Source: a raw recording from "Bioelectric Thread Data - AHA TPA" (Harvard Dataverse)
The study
Fibrin threads seeded with human iPSC-derived cardiomyocytes (WTC-GCaMP6f) and 5% cardiac fibroblasts are meant to carry excitation between pieces of heart tissue. The collection maps thread electrophysiology and calcium handling under different fabrication conditions.

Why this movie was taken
It is one of repeated, non-independent trials on one thread, unpaced or paced at 0.5-2 Hz; here 2 Hz, site logged as "top right". RPMI/B27 culture is inferred from file names. Four panels show one field; channel identities are inferred from the signals. Top: voltage dye di-4-ANEPPS, raw at left, -dF/F (0-2%) at right, dominated by motion and vibration and not a reliable voltage readout. Bottom: GCaMP6f, raw at left, dF/F (0-20.5%) at right, brighter when calcium is higher. Change runs black-purple-orange-pale yellow against a running baseline (2 s top, 4 s bottom), lightly smoothed. 409 frames of 20 ms, averaged from 1 ms, cover 0-8.18 s; 60 µm per pixel (logged 12 mm field). Trigger: 16 pulses, first at 0.29 s, then every 0.500 s. Motion is uncorrected; glow beside tissue may be scattered light; use of a contraction blocker is not recorded.

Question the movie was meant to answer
Does calcium in the thread change during 2 Hz pacing, where and when, and how does any activity relate to the stimuli?

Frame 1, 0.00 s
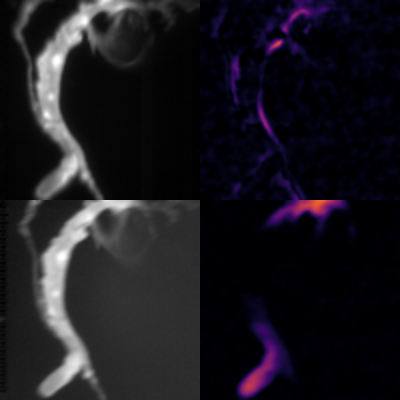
The tissue is a fibrin thread seeded with human iPSC-derived cardiomyocytes and a few cardiac fibroblasts, built as a living conductor between pieces of heart tissue. In cardiomyocytes generally, depolarization opens L-type calcium channels, and the entering calcium triggers further release from the sarcoplasmic reticulum, driving contraction. SERCA and sodium-calcium exchange then clear it. Gap junctions pass excitation from cell to cell, so well-coupled tissue should carry each beat along as a wave. GCaMP6f reports that calcium with some lag, and each 60 µm pixel pools many cells. Pacing at 2 Hz asks whether the tissue can answer every 500 ms, and whether all of it answers together.

Calcium is already raised before the first logged pulse at 0.29 s. It is high in two separated regions, the upper end of the thread and the short lower limb, and fades up from that limb into the adjoining shaft. The long stretch between them sits near baseline although its resting fluorescence is strong, so missing indicator does not explain its silence. The cells may be beating spontaneously or recovering from an earlier beat, perhaps one paced before recording began. One frame cannot show whether calcium is rising or falling, or whether the two regions are electrically connected.

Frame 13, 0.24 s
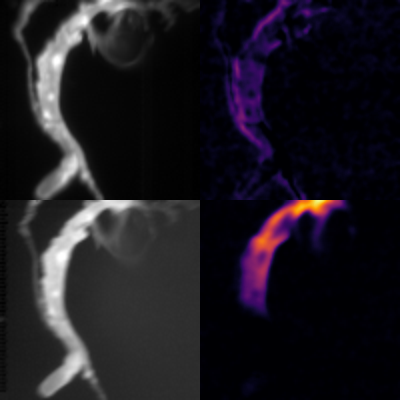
A calcium wave is travelling down the thread from its upper end. The front has swept about 5 mm into the stretch that was silent at 0 s, so those cells were resting between beats, not inactive. It crosses the whole width of the thread and advances steadily at roughly 2 cm/s, a pattern that fits excitation passing between coupled cardiomyocytes, each releasing its own calcium. That is slow beside iPSC-cardiomyocyte sheets, which conducted at about 9 cm/s under 1 Hz pacing in one study (PMC7844414). Weak coupling is a more likely reason than incomplete recovery, because the same thread, recorded unpaced after at least 5 s of rest, conducts at only about 2.4-3 cm/s. Calcium behind the front keeps rising, partly because release and GCaMP6f binding take time.

Calcium in the lower limb falls almost to baseline, presumably through SERCA and sodium-calcium exchange. The shaft clears before the limb's tip, as expected if an earlier wave ran the same way and reached the tip last. The advancing wave was under way before the 0.29 s pulse, so that pulse did not start it. Unrecorded earlier pacing is the likelier trigger, since in each of two unpaced recordings this thread beat only once in about 8 s, starting in the shaft and not at the upper end.

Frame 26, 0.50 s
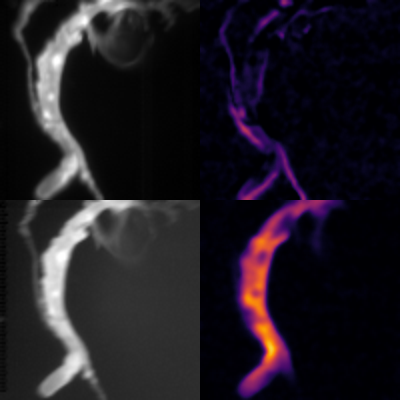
The wave finishes its run: excitation passes down the shaft, through the fork and out to the tip of the lower limb, so the limb and the upper thread now look functionally coupled. The calcium front moves at about 2.0 cm/s in the shaft and about 2.5 cm/s through the fork and limb, passing the fork at about 0.40 s and reaching the tip by 0.50 s. It shows no slowing or obvious block where the geometry changes.

Recovery begins in the same order. Calcium at the upper edge peaks near 0.24 s and is clearly falling by 0.36 s, while cells near the fork are still accumulating it and by 0.50 s have the highest dF/F. Reuptake and extrusion have probably overtaken release upstream.

The 0.29 s pulse landed mid-wave and had no visible effect: the front gained no second origin, and 210 ms later the upper end shows only decay. If the pulse was delivered there, those cells were probably still refractory, although a subthreshold pulse would look the same.

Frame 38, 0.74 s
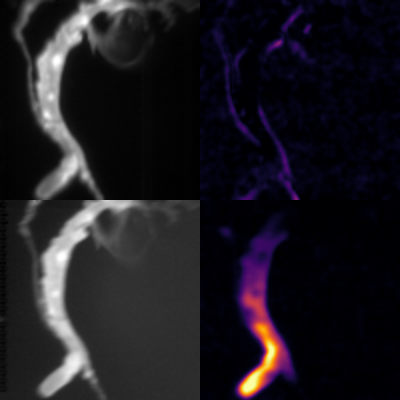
The thread is relaxing from this beat in the order it was excited. Calcium drains from the upper end, which is almost back to baseline by 0.74 s, then from the mid-shaft. The lower limb, reached last, keeps accumulating calcium through to the end of this interval. This head-to-tail gradient reflects staggered activation, with SERCA and sodium-calcium exchange probably already dominating upstream while release and GCaMP6f binding catch up in the limb. The limb's larger dF/F probably owes most to its dimmer resting fluorescence, little more than half that of the mid-shaft, because the absolute rise in GCaMP6f signal is similar in both.

No second wave has started at the upper end, although its calcium was already raised at 0 s. Successive beats there are therefore more than 0.74 s apart, so the tissue is not answering every 500 ms here. The next pulse, due at 0.79 s, will meet a cleared upper end and a still-loaded limb.

A faint calcium rise appears in the slender side strand after about 0.6 s. It is probably a few active cells and not motion, since the other camera shows no matching change there.

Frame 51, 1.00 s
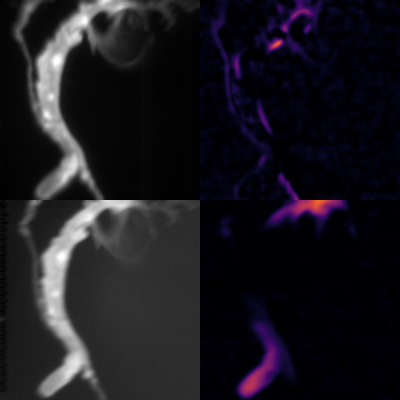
A second wave is entering the thread from its upper end while the previous one drains from the lower limb. Calcium first rises along the upper edge of the view at about 0.86 s, then spreads toward the shaft, again at roughly 2 cm/s. The origin may lie outside the field.

This rise follows the 0.79 s pulse by about 60 ms, and the logged site is "top right", so the pulse may have captured recovered cells there. A spontaneous beat is less likely: left unpaced, the same thread beat only once in about 8 s, from its shaft outward. Within this movie so far, though, answering alternate pulses and free-running near 1 Hz would look alike, and the preceding wave, perhaps 1 s earlier, predated the first logged pulse.

Downstream, the shaft returns to baseline first, then calcium declines at the fork and finally in the limb's tip, which still holds a residue. With calcium high at both ends, the thread again resembles 0 s, supporting the idea that two successive beats overlapped then. The side-strand cells are past their peak and still slightly raised.

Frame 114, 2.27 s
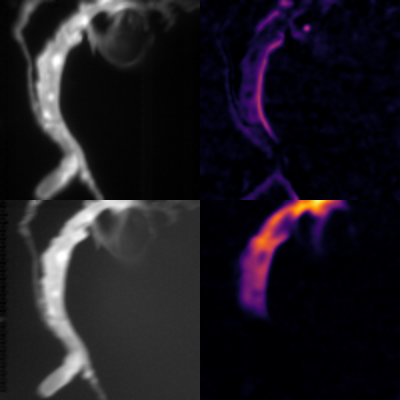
The thread completes a second full beat and starts a third, repeating the same sequence. The second wave runs through the shaft to the fork by 1.42 s and fills the limb by 1.64 s, then calcium clears from the top downward, leaving the upper end at baseline by 1.84 s. The third wave enters there by about 1.87 s and is mid-shaft at 2.27 s, with similar speed and strength.

Comparing equivalent wave positions gives a beat period close to 1.0 s, two stimulus intervals. The 0.79 and 1.79 s pulses are each followed by a wave about 60 ms later; the 1.29 s pulse, arriving while upper calcium is high, starts none. This favors 2:1 capture, with skipped pulses probably meeting refractory cells. The first wave also fits if pacing preceded the recording.

Two small spots in the shaft, bright at rest, rise and fall with each beat like their surroundings, but by a smaller fraction (about 7-10% against 10-16%). Their absolute rise is probably much the same, so extra steady fluorescence, perhaps from clumped or thicker tissue, could explain the weaker dF/F. The wave crosses them.

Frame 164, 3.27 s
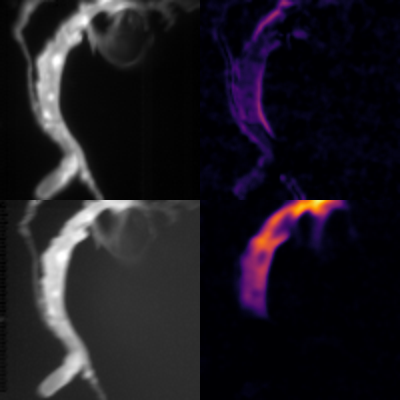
The thread completes its third beat and is already partway through a fourth, with no visible change in rhythm, route or strength. The third wave passes the fork and reaches the limb's tip by 2.61 s. Calcium then clears from the top, and the limb is the last to empty. The fourth wave is entering the upper end by about 2.87 s, and at 3.27 s its front is almost exactly where the third's was at 2.27 s.

That puts the period at 1.00 s to within about one frame. The 2.29 s pulse finds upper cells loaded with calcium and starts no wave. The 2.79 s pulse finds them back at baseline, and calcium is rising there about 60 ms later, the same delay as in earlier beats. A free-running rhythm would have to match two pulse intervals by chance, and the thread did not run near 1 Hz when left unpaced, so 2:1 capture is now much more likely.

The upper calcium transient outlasts the 500 ms interval, but calcium does not measure refractoriness: in iPSC-cardiomyocytes it can last more than twice as long as the action potential (PMC6078349). Paced every 625 ms, this same thread answers every pulse, so its limit probably lies between 500 and 625 ms. Successive conducted beats look alike, with no obvious alternation in strength.

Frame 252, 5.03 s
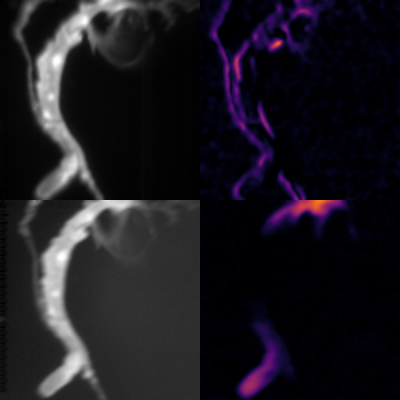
The thread is holding a stable 1.00 s rhythm at half the pacing rate. Fewer than two cycles have passed, and calcium is distributed almost identically at 4.03 and 5.03 s, with no visible slowing, rerouting or beat-to-beat weakening.

The fifth wave crosses the shaft and reaches the limb's tip by 4.53 s; the sixth begins to enter at about 4.86 s, again some 60 ms after the 4.79 s pulse. The 4.29 s pulse arrives while upper-end calcium is near its peak, and only decay follows there. Those cells are probably still repolarizing or refractory. By 4.77 s they have cleared, so the next pulse finds them ready. The unchanging delay strengthens the case for 2:1 capture, because a spontaneous beat, even one near 1 Hz, would be expected to drift against the pulses.

Excitation takes roughly 0.6 s to travel from the upper edge to the tip, more than one pacing interval, leaving the ends strongly out of phase. As a bridge between heart tissues, such a thread would probably pass on each beat too late for synchronous contraction.

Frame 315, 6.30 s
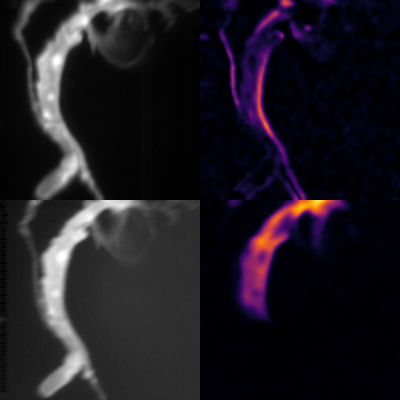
The thread carries its sixth beat to the tip of the lower limb and launches a seventh, still one response for every two pulses. At 6.30 s the new front lies about where the third and fourth did at 2.27 and 3.27 s, so route and timing have held for several beats without visible fatigue. The 5.29 s pulse meets upper-end calcium near its peak and is followed only by decay; after the 5.79 s pulse, calcium is rising at the upper edge by 5.87 s.

Long calcium transients are not confined to the upper end. Cells near the fork keep calcium elevated from at least 5.45 to 6.09 s, longer than one pacing interval. This need not set the limit: paced at 1.6 Hz, the same thread shortens its transients by about a third, starts each beat before calcium has cleared as fully as here, and answers every pulse. Slow recovery of excitability is therefore a likelier cause of the skipped beats than calcium clearance itself. The limb empties by 6.30 s, ahead of the next wave.

The side-strand cells light up again from about 5.3 to 5.8 s, for the first time since the first beat. They skipped the beats between and return earlier in the cycle, so they are probably firing independently of the thread.

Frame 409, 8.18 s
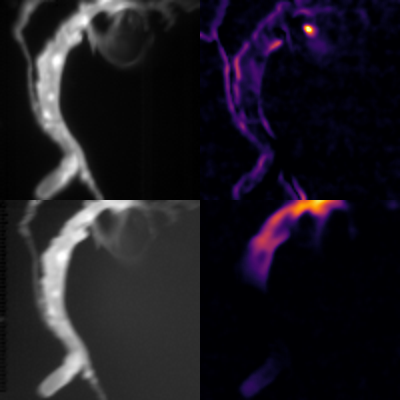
The thread carries its eighth wave to the limb's tip and launches a ninth, completing the recording at one beat for every two pulses. The eighth wave reaches the fork by 7.42 s; limb calcium peaks near 7.80 s as the upper thread returns to baseline. The 7.29 s pulse lands while upper-end calcium is near its peak and is followed there only by decay. The last pulse, at 7.79 s, meets cleared cells, and calcium rises at the upper edge by about 7.88 s.

Calcium is distributed almost identically at 7.18 and 8.18 s, so conduction and recovery show no visible fatigue. New waves thus follow eight of the sixteen pulses, always on the same alternation and with the same delay of about 60 ms. That makes 2:1 capture much the best reading, probably because cells recover too slowly for 500 ms pacing. Other recordings of this thread agree: it answers every pulse at 1.2 and 1.6 Hz, repeats the 2:1 response in a second 2 Hz trial, and unpaced beats only once in about 8 s, from the shaft outward. A spontaneous 1 Hz rhythm is therefore unlikely, although these trials are not independent and the voltage signal cannot show refractoriness directly.

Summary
The thread works as a one-way relay in which cardiomyocytes excite their neighbours, probably through gap junctions, and each releases calcium that is largely cleared before the next beat. At 0 s calcium is high at both ends, because one wave is finishing in the lower limb as another starts at the upper edge. That wave sweeps down the shaft at roughly 2 cm/s, passes the fork near 0.40 s and reaches the limb's tip by 0.50 s. Calcium then clears from the top downward, presumably by SERCA and sodium-calcium exchange. New waves enter from the top about 60 ms after the pulses at 0.79, 1.79, 2.79 s and so on to 7.79 s. The kymograph shows eight nearly identical beats near the fork, 1.00 s apart. Travel from upper edge to tip takes about 0.6 s, so successive beats overlap in the thread. Route, timing and strength show no visible fatigue through 8.18 s.

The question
Calcium clearly changes, all along the thread in sequence, from upper edge to lower limb (0.24-0.50 s, 2.27 s; kymograph). Eight of sixteen pulses are each followed by a wave after the same delay, about 60 ms. The others (0.29, 1.29 s and so on) arrive while upper calcium is high and start none. This is best read as 2:1 capture, with skipped pulses probably meeting refractory cells. The same thread supports it in other trials: a second 2 Hz recording repeats the pattern, 1.2 and 1.6 Hz pacing is followed beat for beat, and two unpaced recordings each show a single beat in about 8 s, starting in the shaft and spreading both ways. The shortest interval it can follow thus probably lies between 500 and 625 ms. The first wave, and the one draining at 0 s, predate the first logged pulse but fit a pulse train that was already running. The trials are not independent and voltage is not readable here, so refractoriness itself is inferred. A pulse train of shifted phase, or single premature pulses, would test it.

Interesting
First, conduction is slow, against about 9 cm/s in an iPSC-cardiomyocyte sheet paced at 1 Hz (PMC7844414), yet shows no slowing or block at the fork. Incomplete recovery contributes a little, since the thread conducts about 20% more slowly at 1.6 Hz than at the 1 Hz response here. It is not the main cause, because unpaced beats after at least 5 s of rest still travel at only about 2.4-3 cm/s. Weak coupling, low excitability, or sparse or misaligned cells remain. I am confident of the delay but not of the cause. Connexin-43 and alignment staining would test this.

Second, cells just above the fork and in the limb's tip give the largest dF/F in every beat, reaching the top of the display scale. This probably reflects dimmer resting fluorescence more than stronger release, because the absolute rise there is no larger than elsewhere in the thread. Imaging with a contraction blocker, then caffeine to empty calcium stores, and cell counts there would settle it.

Third, a spot in the slender side strand lights up only twice, at about 0.6-1.1 and 5.3-5.8 s, at different phases of the thread's beat. Similar slow events recur there 4-6 s apart in other paced trials, whatever the rate. A few cells probably beat spontaneously without being coupled to the thread. Confidence is moderate, since the signal is faint, though the other camera shows no matching motion. Higher-magnification calcium imaging with troponin staining could identify them.

